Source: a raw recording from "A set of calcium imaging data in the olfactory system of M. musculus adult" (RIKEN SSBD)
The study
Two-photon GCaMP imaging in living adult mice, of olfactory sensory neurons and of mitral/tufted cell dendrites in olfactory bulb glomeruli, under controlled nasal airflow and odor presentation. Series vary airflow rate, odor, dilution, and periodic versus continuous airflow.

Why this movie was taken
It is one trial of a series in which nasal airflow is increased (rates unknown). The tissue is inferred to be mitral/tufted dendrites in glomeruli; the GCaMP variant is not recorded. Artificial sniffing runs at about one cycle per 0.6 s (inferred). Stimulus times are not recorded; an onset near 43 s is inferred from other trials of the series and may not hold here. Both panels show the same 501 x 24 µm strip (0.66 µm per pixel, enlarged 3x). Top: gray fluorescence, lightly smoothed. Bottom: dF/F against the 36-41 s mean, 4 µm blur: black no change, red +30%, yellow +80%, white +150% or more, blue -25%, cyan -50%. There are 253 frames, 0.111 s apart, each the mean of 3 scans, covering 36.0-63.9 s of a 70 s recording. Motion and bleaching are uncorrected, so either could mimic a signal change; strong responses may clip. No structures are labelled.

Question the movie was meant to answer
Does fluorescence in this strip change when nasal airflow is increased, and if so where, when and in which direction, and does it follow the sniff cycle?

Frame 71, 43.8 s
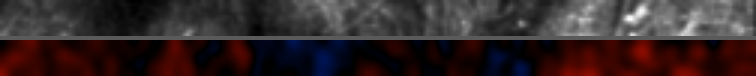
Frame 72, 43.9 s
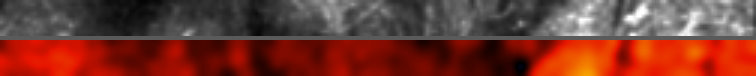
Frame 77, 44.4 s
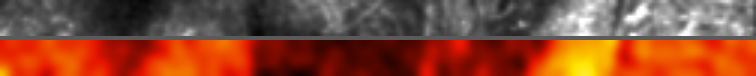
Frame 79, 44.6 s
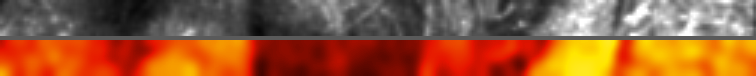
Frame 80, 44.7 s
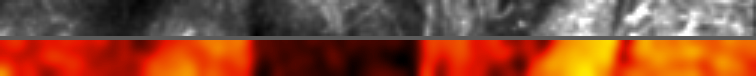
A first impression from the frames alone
A sniff-following middle territory is almost spared while both neighbours are recruited, and is below rest while they remain high. Seen: the middle tufts have clear resting sniff swings, yet during the response they only reach about +22%. By 45.5 s they are below rest while both neighbours are still clearly raised, with sharp borders lying in darker gaps. Established: glomeruli differ in sensory input, and periglomerular and short-axon cells can inhibit neighbouring tufts. Inference: resting sniff coupling does not predict recruitment by the inferred airflow step. Either this glomerulus is already near its ceiling for mechanical drive, or lateral inhibition from active neighbours cancels added input. The trough is within its usual range, so active suppression is not proven.

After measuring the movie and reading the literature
Strong sniff-follower barely joins the airflow response
In one mouse smell-centre recording, one patch that pulses strongly with every artificial sniff responds far less than all five other measured regions when the air stimulus steps up, while its sniff pulse keeps the same size.

What cannot be tested comes first: there is no second trial or movie, no sensory-axon image, no drug test and no record of flow times. Everything below is one territory in one trial, and its cause is untested.

Glomeruli of the olfactory bulb each receive one receptor type, and air movement alone drives many of them. This trial steps up the airflow, apparently from about 43.8 to 56 s (inferred from the signal).

The reader's pattern is real. A territory about 105 um wide, glomerulus-sized with clear borders, follows the 1.66 Hz sniff at a relative amplitude of 0.153, more than 5 of 5 other regions (0.040-0.100). At the step it rises least: +0.13 against +0.42 to +0.82. The cleanest test divides each place's step by its own resting sniff amplitude, so baseline brightness cancels. All 9 middle windows give 0.76-1.62 and all 33 other windows at least 5.01. In absolute brightness, however, its sniff swing is only second largest, behind the far-right region.

The 'below rest' part is narrower than written. At 45.5 s the middle is at -0.06 while adjacent regions are near +0.25, but this is an ordinary sniff trough; resting troughs reach -0.12. Whole-sniff means fall from +0.18 to zero and not below in those frames; later, 1 of 20 cycles dips to -0.03. No net suppression is shown.

The sniff pulse keeps its size during the step (0.152 to 0.150) and is slightly smaller afterwards (0.137). That is not unique: three of five other regions grow, one does not change and one is unclear. The brief rise fades in about 1 s, faster than four of five regions but overlapping the fifth. After the step the middle dips and recovers while others stay lower, but their resting baselines were already sloping down, so that contrast is weak.

Could processing have made it? In-plane shift is at most 0.09 px, no middle pixel saturates, three-scan averaging applies to every region alike, and the strip's rows agree. z-motion cannot be excluded but would not produce these borders.

Explanation: input that differs between glomeruli is simplest (about 60%). Inhibition from active neighbours (25%) remains open, since cancelling added input without net suppression would look the same. A ceiling is unlikely, because the first step sniff reached +0.37.

The likely source paper was not readable; citing work says it reports airflow responses varying between glomeruli. Nearest opened is PMC3027679: slow LFP modulation did not change with flow rate without odour. Left as new is one glomerulus-sized example in which strong sniff-locking and a weak step response coexist; no general rule follows.

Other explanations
(a) Lateral or feed-forward inhibition cancels added input, about 25%. For: the middle's excess fades (tau 0.97-1.27 s over 8 fits) while neighbour D is still rising; subtracting 10-20% neighbour bleed leaves -0.01 to -0.04 at 46-48 s. Against: no cycle mean below rest in frames 72-101 and no loss of sniff amplitude. Bleed looks small: the middle's right part is about +0.02 to +0.05 beside a +0.5 neighbour. Cancellation of input without net suppression would look the same, so it is not excluded.
(b) Ceiling, about 7%. Weakened: the first step sniff reaches +0.37 against resting peaks of 0.11-0.19. An adapted steady state is not excluded.
(c) The small early rise is only out-of-focus light, about 5%. Against: it fades while adjacent D rises. For: it shares the onset frame.
(d) Motion, bleaching or display artefact, about 3%. Against: shift at most 0.09 px, both panels agree on the ordering, and the ratio is independent of F0. z-shift cannot be excluded but would not give these borders.

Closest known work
Nearest opened: PMC3027679, rat M/T units and LFP under controlled nasal flow. Same: deodorised airflow synchronises M/T cells to the cycle, slow LFP modulation did not change with flow rate, and cells whose odour response changed with flow were not systematically those whose spontaneous activity did. Differs: single units, no glomerular map, no step. What is left as new: one glomerulus-sized territory in which strong sniff-locking and a small step response coexist, beside strongly recruited neighbours.
PMC13116878 (opened): glomerulus-specific basal activity, partly airflow-driven. Differs: no flow step, no sniff amplitude.
PMC3398873 (opened): tonic and phasic glomerular components depend on flow rate and inspired volume respectively. Differs: odour-evoked, voltage dye, rat.
PMC7378796 (opened): sniff-locking across glomeruli and cells. Differs: no flow step in the passages read.
PMC6367436 (opened): strong lateral inhibition is scarce (about 5% of spots), though some neurons get much more. Differs: optogenetic, single cells.
PMC12506969 (opened): airflow recruits bulb interneurons. Differs: no glomerular map in the passages read.
PMC11908152 (not opened, abstract only): model with intra- and interglomerular inhibition, for odour.

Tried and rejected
Active suppression in frames 72-101: not shown; cycle means stay at or above rest. Ceiling: weakened by the +0.37 first peak. Neighbour bleed 0-20%: slight negative residual only at 10% or more. General inverse relation of sniff amplitude and step: vanishes without the middle. 'Largest sniff swing' in absolute brightness: false, F is larger. Fast adaptation unique to the middle: not supported, E overlaps, and left and right sub-parts of the middle give 0.76-4.71 s. Contrast after offset as a level code: confounded by drift in the other regions. Neighbours 'remain high' later: F is at rest by 49-56 s. Projection and averaging: strip rows checked separately, same result. Sniff phase against an external clock: no trigger, not testable. First motion test crashed, replaced.

